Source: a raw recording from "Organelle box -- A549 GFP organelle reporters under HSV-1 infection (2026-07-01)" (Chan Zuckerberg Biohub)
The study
Live A549 human lung adenocarcinoma cells, each well carrying one GFP-tagged organelle marker, were left uninfected or infected with mCherry-tagged herpes simplex virus 1 at MOI 3, and imaged every 3 h on a spinning-disk confocal.

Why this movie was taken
It is one uninfected control field (well A2, one of 9 fields) for the H2BC21 marker; 16 infected fields (well B2) share layout and contrast. Nobody chose it for what it shows. Top left: GFP-H2BC21 (chromatin), a maximum projection that may not span the cells' whole depth. Top right: label-free phase, one plane. Bottom left: the virus's mCherry channel, one plane; no virus was added here. Bottom right: Hoechst (DNA), one plane. 0.351 µm per pixel. Seven frames, at 0, 3, 6, 9, 12, 15 and 18 h after virus was added to the infected wells; the frame listed as 6 has no cells in focus and is shown black. Cells can move, divide or detach unseen between frames. Fluorescence is shown with gamma 0.7 and fixed contrast; the brightest parts can saturate. No correction for bleaching, drift or focus. Fields of one well may overlap and are not independent replicates.

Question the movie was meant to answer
Without virus, how do chromatin, nuclei and cell shape and number look over 18 h, as a baseline for the infected wells?

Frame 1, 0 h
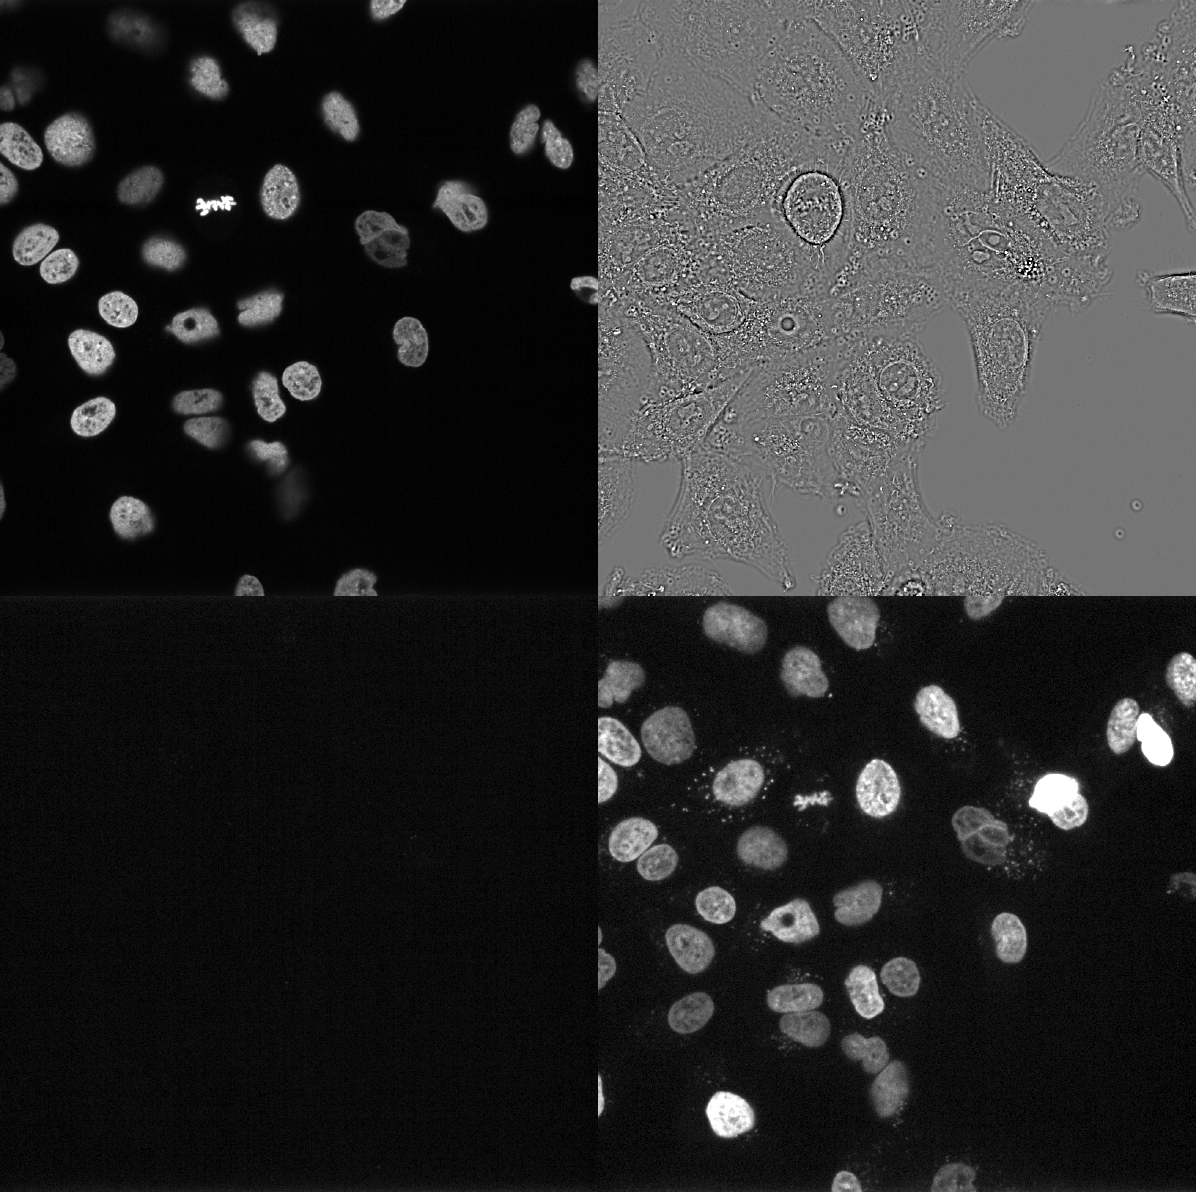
These are A549 lung epithelial cells whose chromatin is reported twice: GFP-H2BC21 is a core histone that packs into nucleosomes, while Hoechst binds the DNA itself. In a cycling cell this chromatin is spread through the nucleus in interphase, then compacts into chromosomes for mitosis. HSV-1 replicates in the nucleus and, in other work, pushes host chromatin to the nuclear edge [PMC5378911], so this virus-free well must show how much chromatin changes through growth, division and imaging alone.

The population is now attached, spread and proliferating. The cells form a patchy sheet with thin lamellae reaching onto bare substrate, which is roughly a quarter of the field and leaves room to divide and migrate. Most of the roughly 40 nuclei are in interphase, with finely textured chromatin and dark gaps that are probably nucleoli. One cell has rounded up on retraction fibres, its chromosomes gathered into a ragged plate, so it is in late prometaphase or metaphase. Nuclear shape already varies without virus: one nucleus is deeply lobed, and another is hollowed where phase shows a round body, probably a vacuole. A few nuclei are far brighter in Hoechst without matching H2B, suggesting unequal dye uptake or efflux, or leaky membranes, rather than more chromatin. Cytoplasmic Hoechst specks may be dye in lysosomes. The mCherry channel is empty, as expected.

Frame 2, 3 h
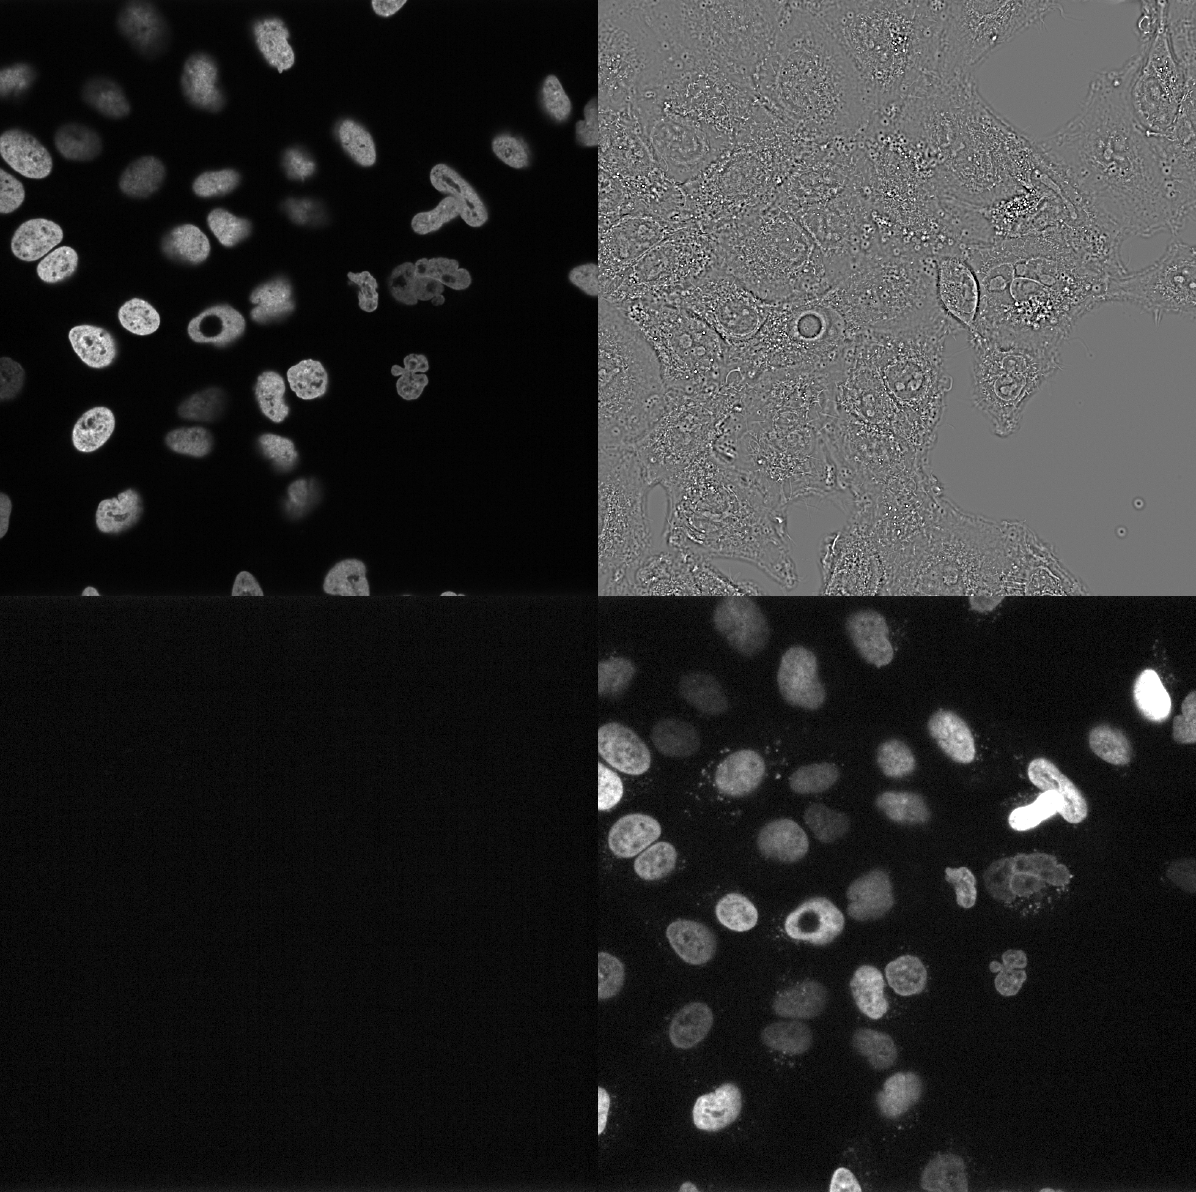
The sheet is dividing and remodelling without virus. The metaphase cell has finished mitosis: its plate and rounded outline are gone, and two smaller, decondensed nuclei nearby are probably its daughters. The large oval nucleus beside it has also given way to a small pair, and the kidney-shaped nucleus at the free edge to two misshapen ones. These probably divided unseen, as mitosis commonly takes about an hour. One edge nucleus is three-lobed with a small bud, suggesting chromosome missegregation or faulty envelope reassembly.

The hollowed nucleus now surrounds a wider hole, matched by a larger round body in phase, so a swelling vacuole is probably displacing chromatin. The multilobed nucleus has spread into more lobes, and the overlapping pair nearby has stretched into elongated shapes. Some strongly Hoechst-bright nuclei persist with ordinary H2B, weakening the leaky-membrane explanation and favouring unequal dye handling. Deformed, hollow or lobed chromatin alone therefore cannot mark infection.

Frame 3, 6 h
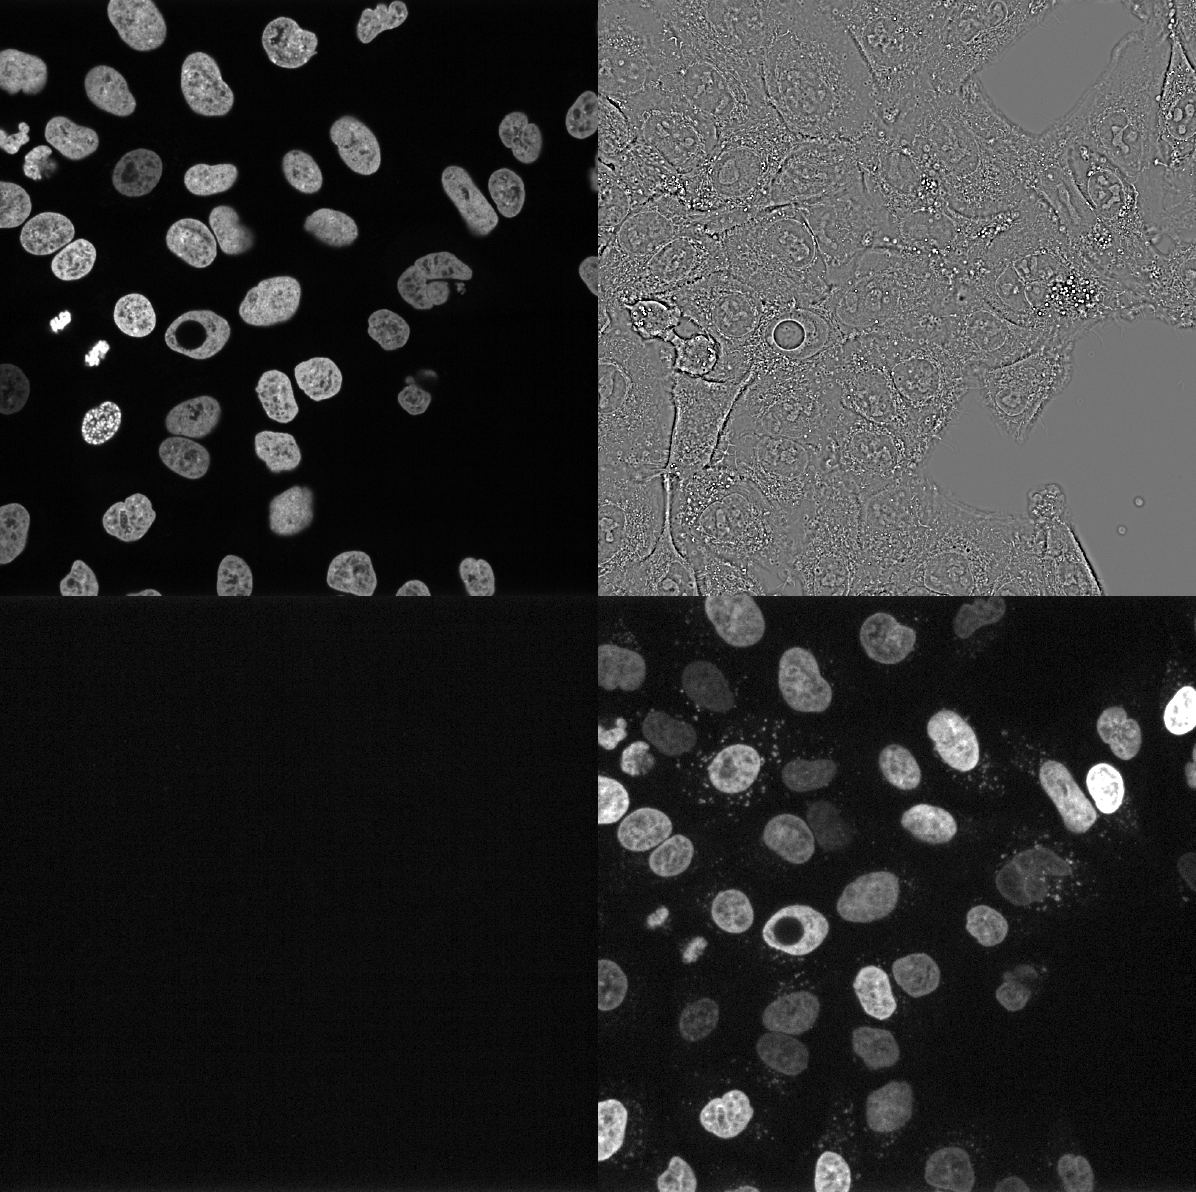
The population keeps cycling without virus. Where one interphase nucleus sat at 3 h, there are now two separate, compact chromatin masses in two small, rounded cells still joined by a thin bridge, so this cell is probably in late anaphase or telophase and completing cytokinesis. The two masses carry equal Hoechst, as expected when sister chromatids share the mother's DNA-bound dye. The nucleus just below has gone from fine texture to many bright H2B clumps, and its cell now has taut, straight edges; this suggests prophase condensation and early rounding. It is dim in Hoechst, again pointing to unequal dye handling.

Abnormal nuclei follow different courses. Of the two misshapen nuclei at the free edge, the wrinkled one appears to have smoothed into an oval, while the three-lobed one stays small and irregular, with one lobe out of focus. The crossed pair now lies side by side. The multilobed nucleus keeps a deep cleft, with small chromatin fragments beside it, possibly micronuclei. The vacuole-like body has widened again, to about 10 µm, yet the surrounding chromatin remains in interphase. Two small, irregular nuclei near the left edge may be recent daughters or dying cells.

Many nuclei look crisper because focus improved, so texture alone is not evidence of chromatin remodelling.

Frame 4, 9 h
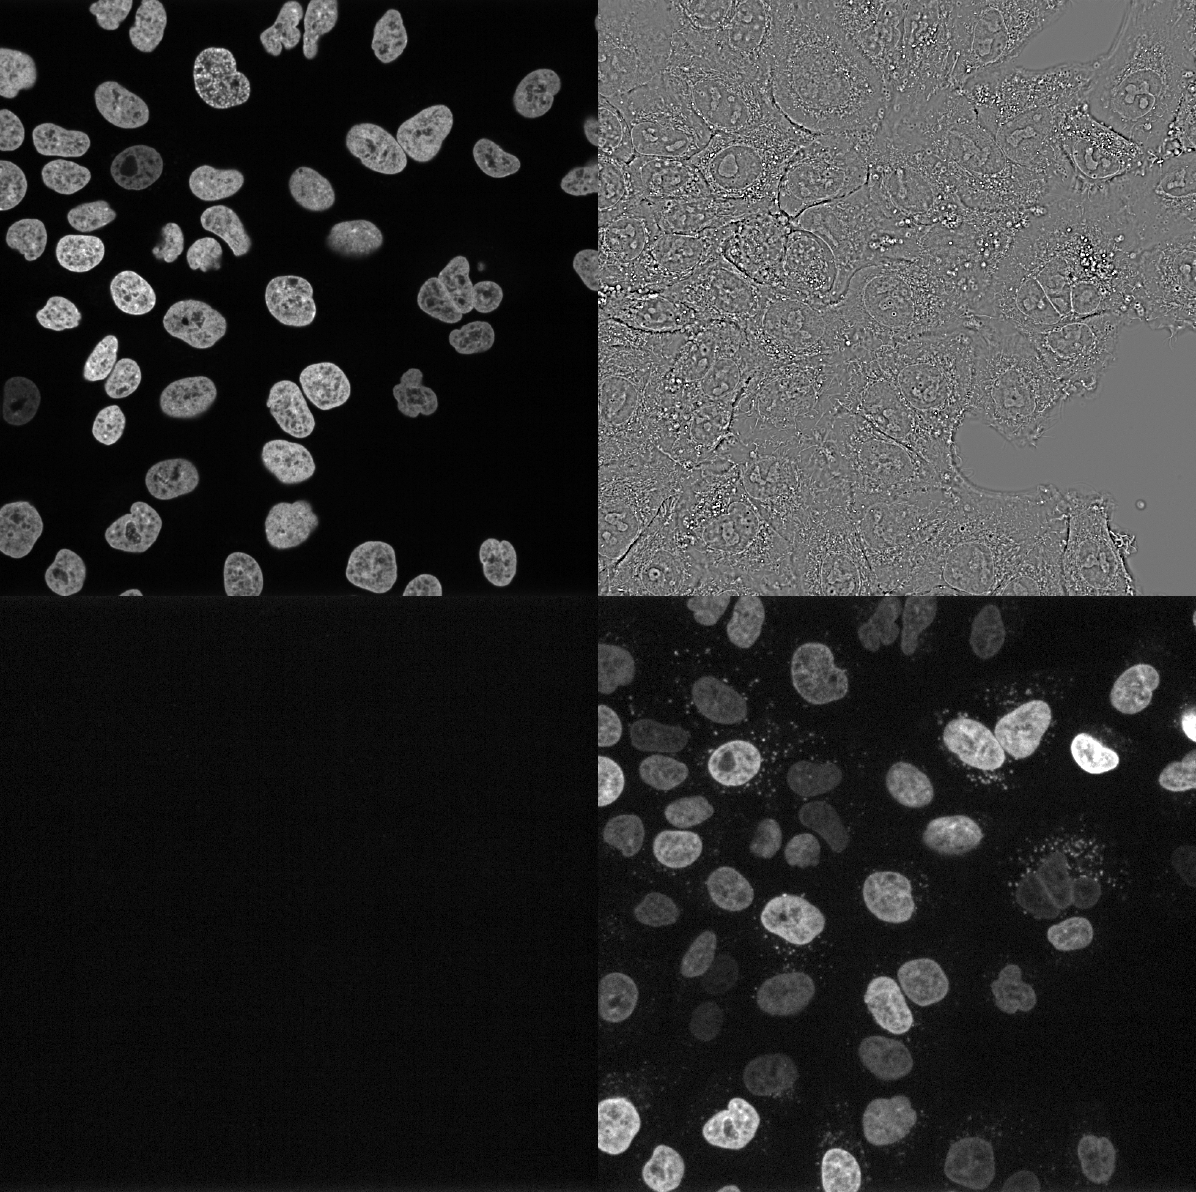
The sheet is completing mitoses and filling in without virus. The anaphase/telophase cell has produced two separate, decondensed nuclei. The clumped nucleus below it has become a small pair, supporting prophase. Both of this pair are very dim in Hoechst, at about half their mother's level or less, as expected if division shares out a limited pool of dye. The neighbouring daughters are brighter but no longer equal, one about 1.5 times the other, although their chromatin masses matched at 6 h. Sisters therefore need not keep the same dye level, through differing uptake, efflux or depth in the single Hoechst plane. Nearby, two small, ragged nuclei lie where one oval sat, probably another division whose nuclei are still re-forming, and a large kidney-shaped nucleus now has coarse H2B clumps, possibly early prophase. At the left edge the two small, irregular nuclei have given way to smooth interphase ones, so they were probably recent daughters rather than dying cells.

The vacuole has vanished in phase, and chromatin fills its former hole except for a shallow fold. The body probably collapsed or was expelled, so that displacement was reversible and the cell survived. The multilobed nucleus has instead resolved into apposed, rounded lobes with a tiny separate body, suggesting lasting fragmentation or multinucleation; perinuclear Hoechst specks cluster beside it. The small edge nucleus also remains lobed.

Cells have spread further, leaving under a tenth of the field bare, and the mCherry channel stays empty.

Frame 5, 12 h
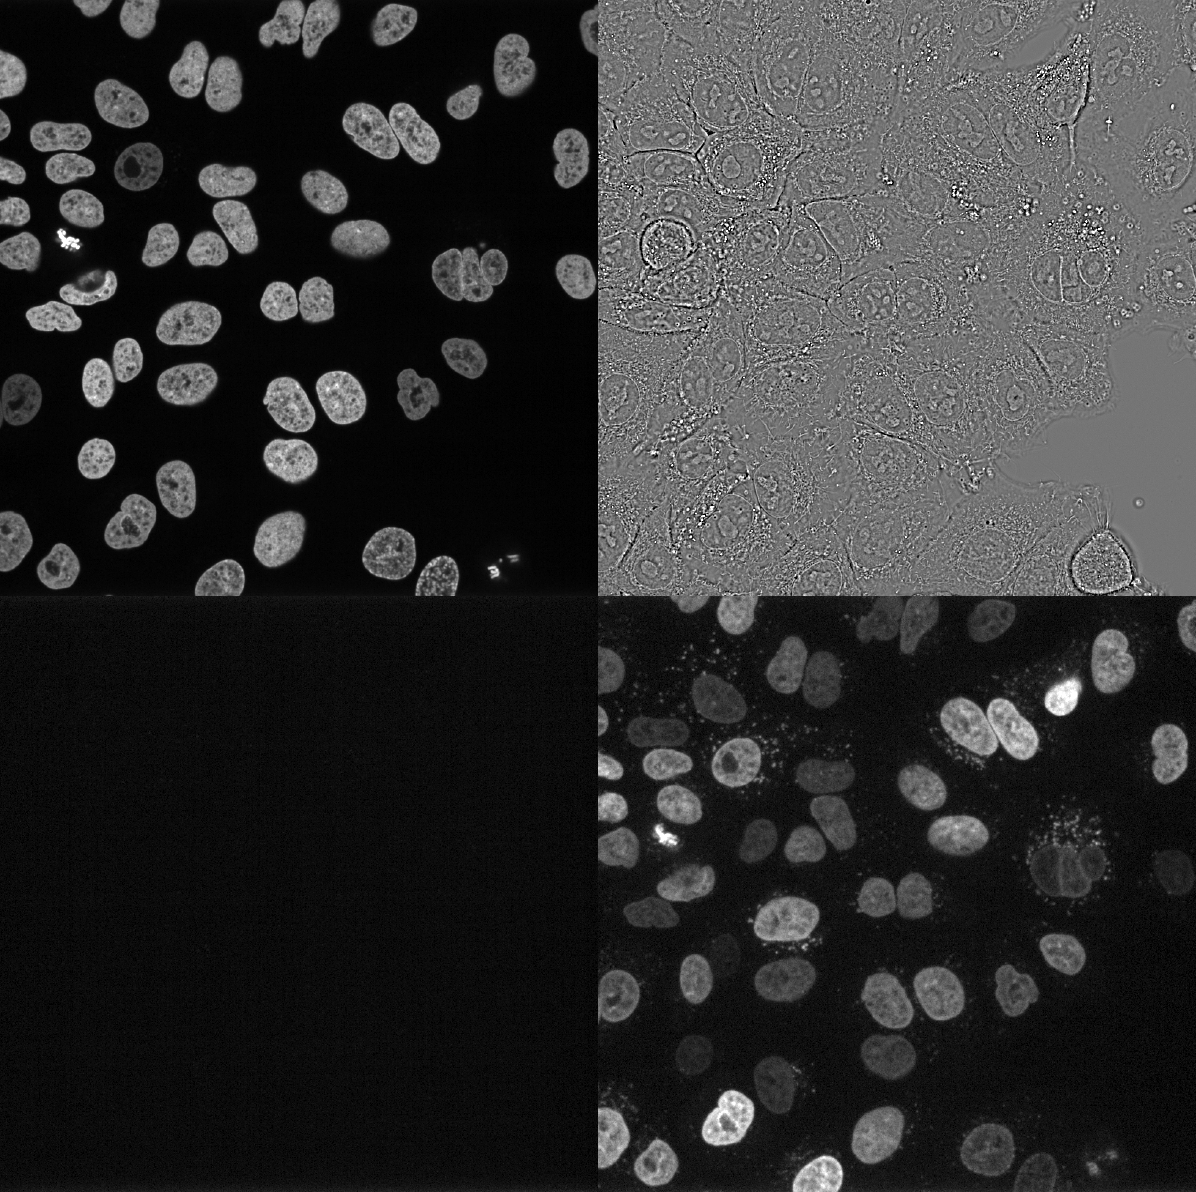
The uninfected sheet keeps sending cells through mitosis. Two cells have rounded up with chromatin compacted into very bright H2B masses. The one near the left edge holds a ragged chromosome cluster, probably in prometaphase. The one at the free edge, on retraction fibres, shows only small separate pieces, perhaps because much of its chromosome mass lies outside the imaged depth. A nucleus beside it is now coarsely clumped, probably prophase. The clumped kidney-shaped nucleus has become two, supporting prophase at 9 h; a finely textured nucleus mid-sheet is also now a pair, so mitosis can fit between frames.

Sister nuclei do not reliably share their Hoechst level. The very dim sisters have moved apart and both stay dim, and the new mid-sheet pair is nearly equal, but three other probable sister pairs now differ about two-fold despite similar H2B. One is the ragged pair, nearly equal at 9 h and now smooth as its nuclei finish re-forming. Dye uptake, efflux or nuclear depth must therefore add to whatever division hands on.

The multilobed nucleus remains three apposed lobes. Near the left mitotic cell, H2B forms a bright crescent around a notch, but the notch holds fainter H2B and Hoechst shows DNA there. This is more likely a folded or dented nucleus, perhaps pressed by its rounded neighbour, than one with an empty cavity. One strongly Hoechst-bright nucleus has shrunk as its cell narrowed, perhaps from contraction or early stress.

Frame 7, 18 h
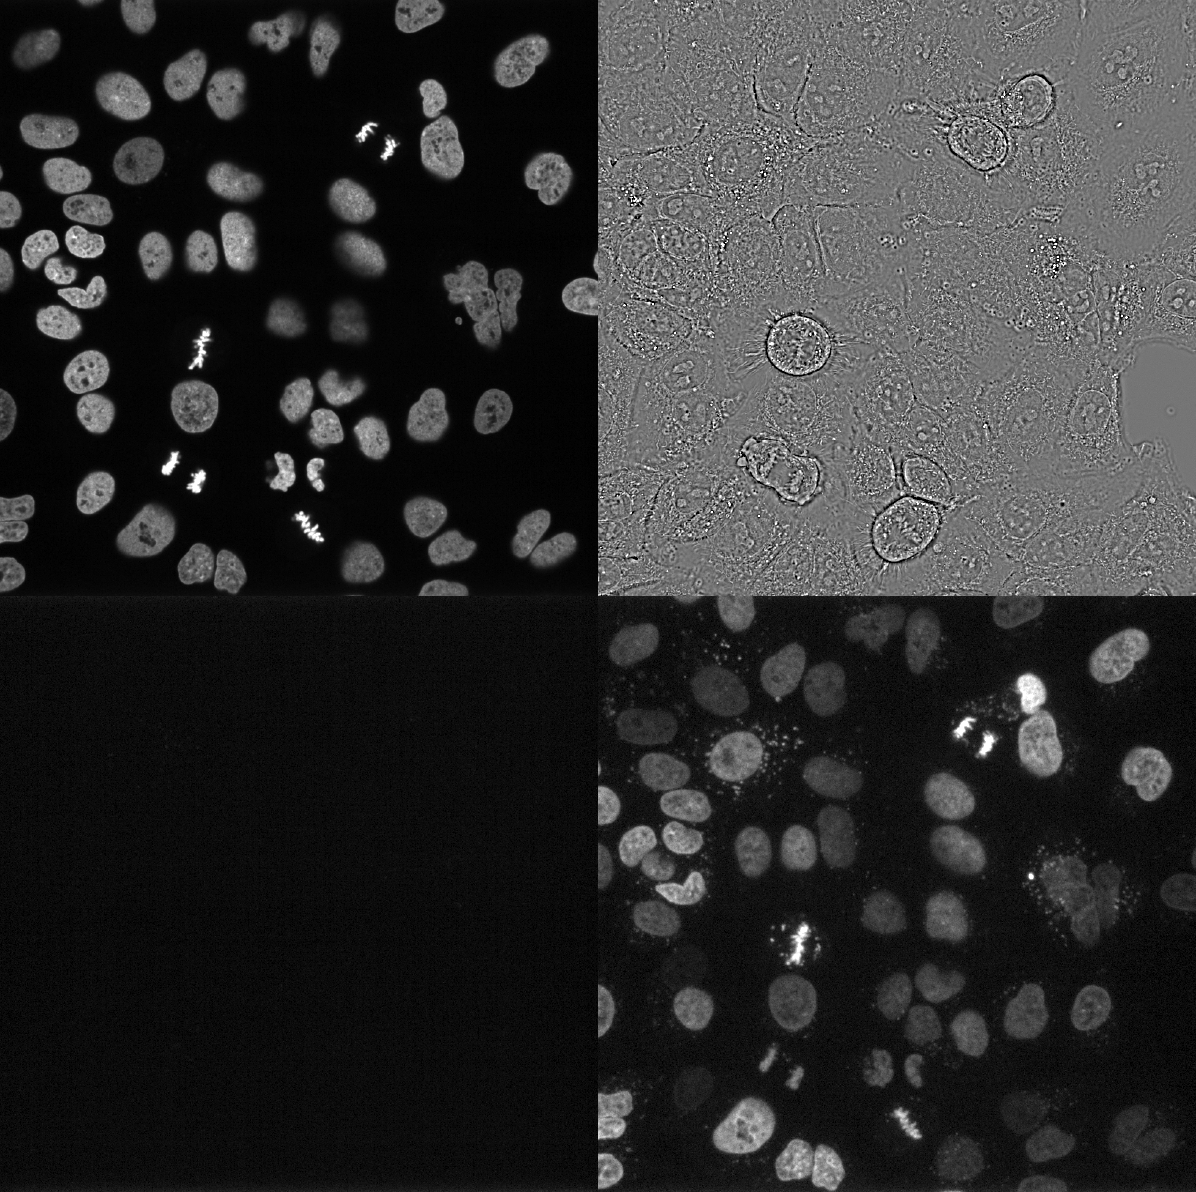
The sheet is still proliferating strongly at 18 h, with no sign that crowding or imaging has stopped the cycle. Five cells are in division: two have edge-on metaphase plates, two are separating chromatids in anaphase, and one has paired, curved masses probably decondensing in telophase. Mid-sheet, two interphase nuclei have become four. Near the former free edge, where one cell was rounded and its neighbour in prophase at 12 h, there are now two pairs of ordinary-sized interphase nuclei, probably the daughters of both. That favours the out-of-depth reading of the small chromosome pieces over fragmentation, though six hours without a view leaves the parentage uncertain.

Hoechst level follows cells into mitosis: the lower anaphase is dim like its probable mother, while the upper one is about three times brighter, like the bright nuclei it probably came from. Within each anaphase the two chromatid sets are equal, so segregation itself appears to share bound dye evenly, and sister differences probably arise later.

The shrunken Hoechst-bright cell has now rounded, yet its small nucleus is uncondensed, favouring stress or detachment over mitosis. The multilobed nucleus has spread into still more lobes, with a small body nearby, and remains dim. The crescent nucleus has probably become angular. Cells have closed nearly all of the bare gap, and mCherry stays empty.

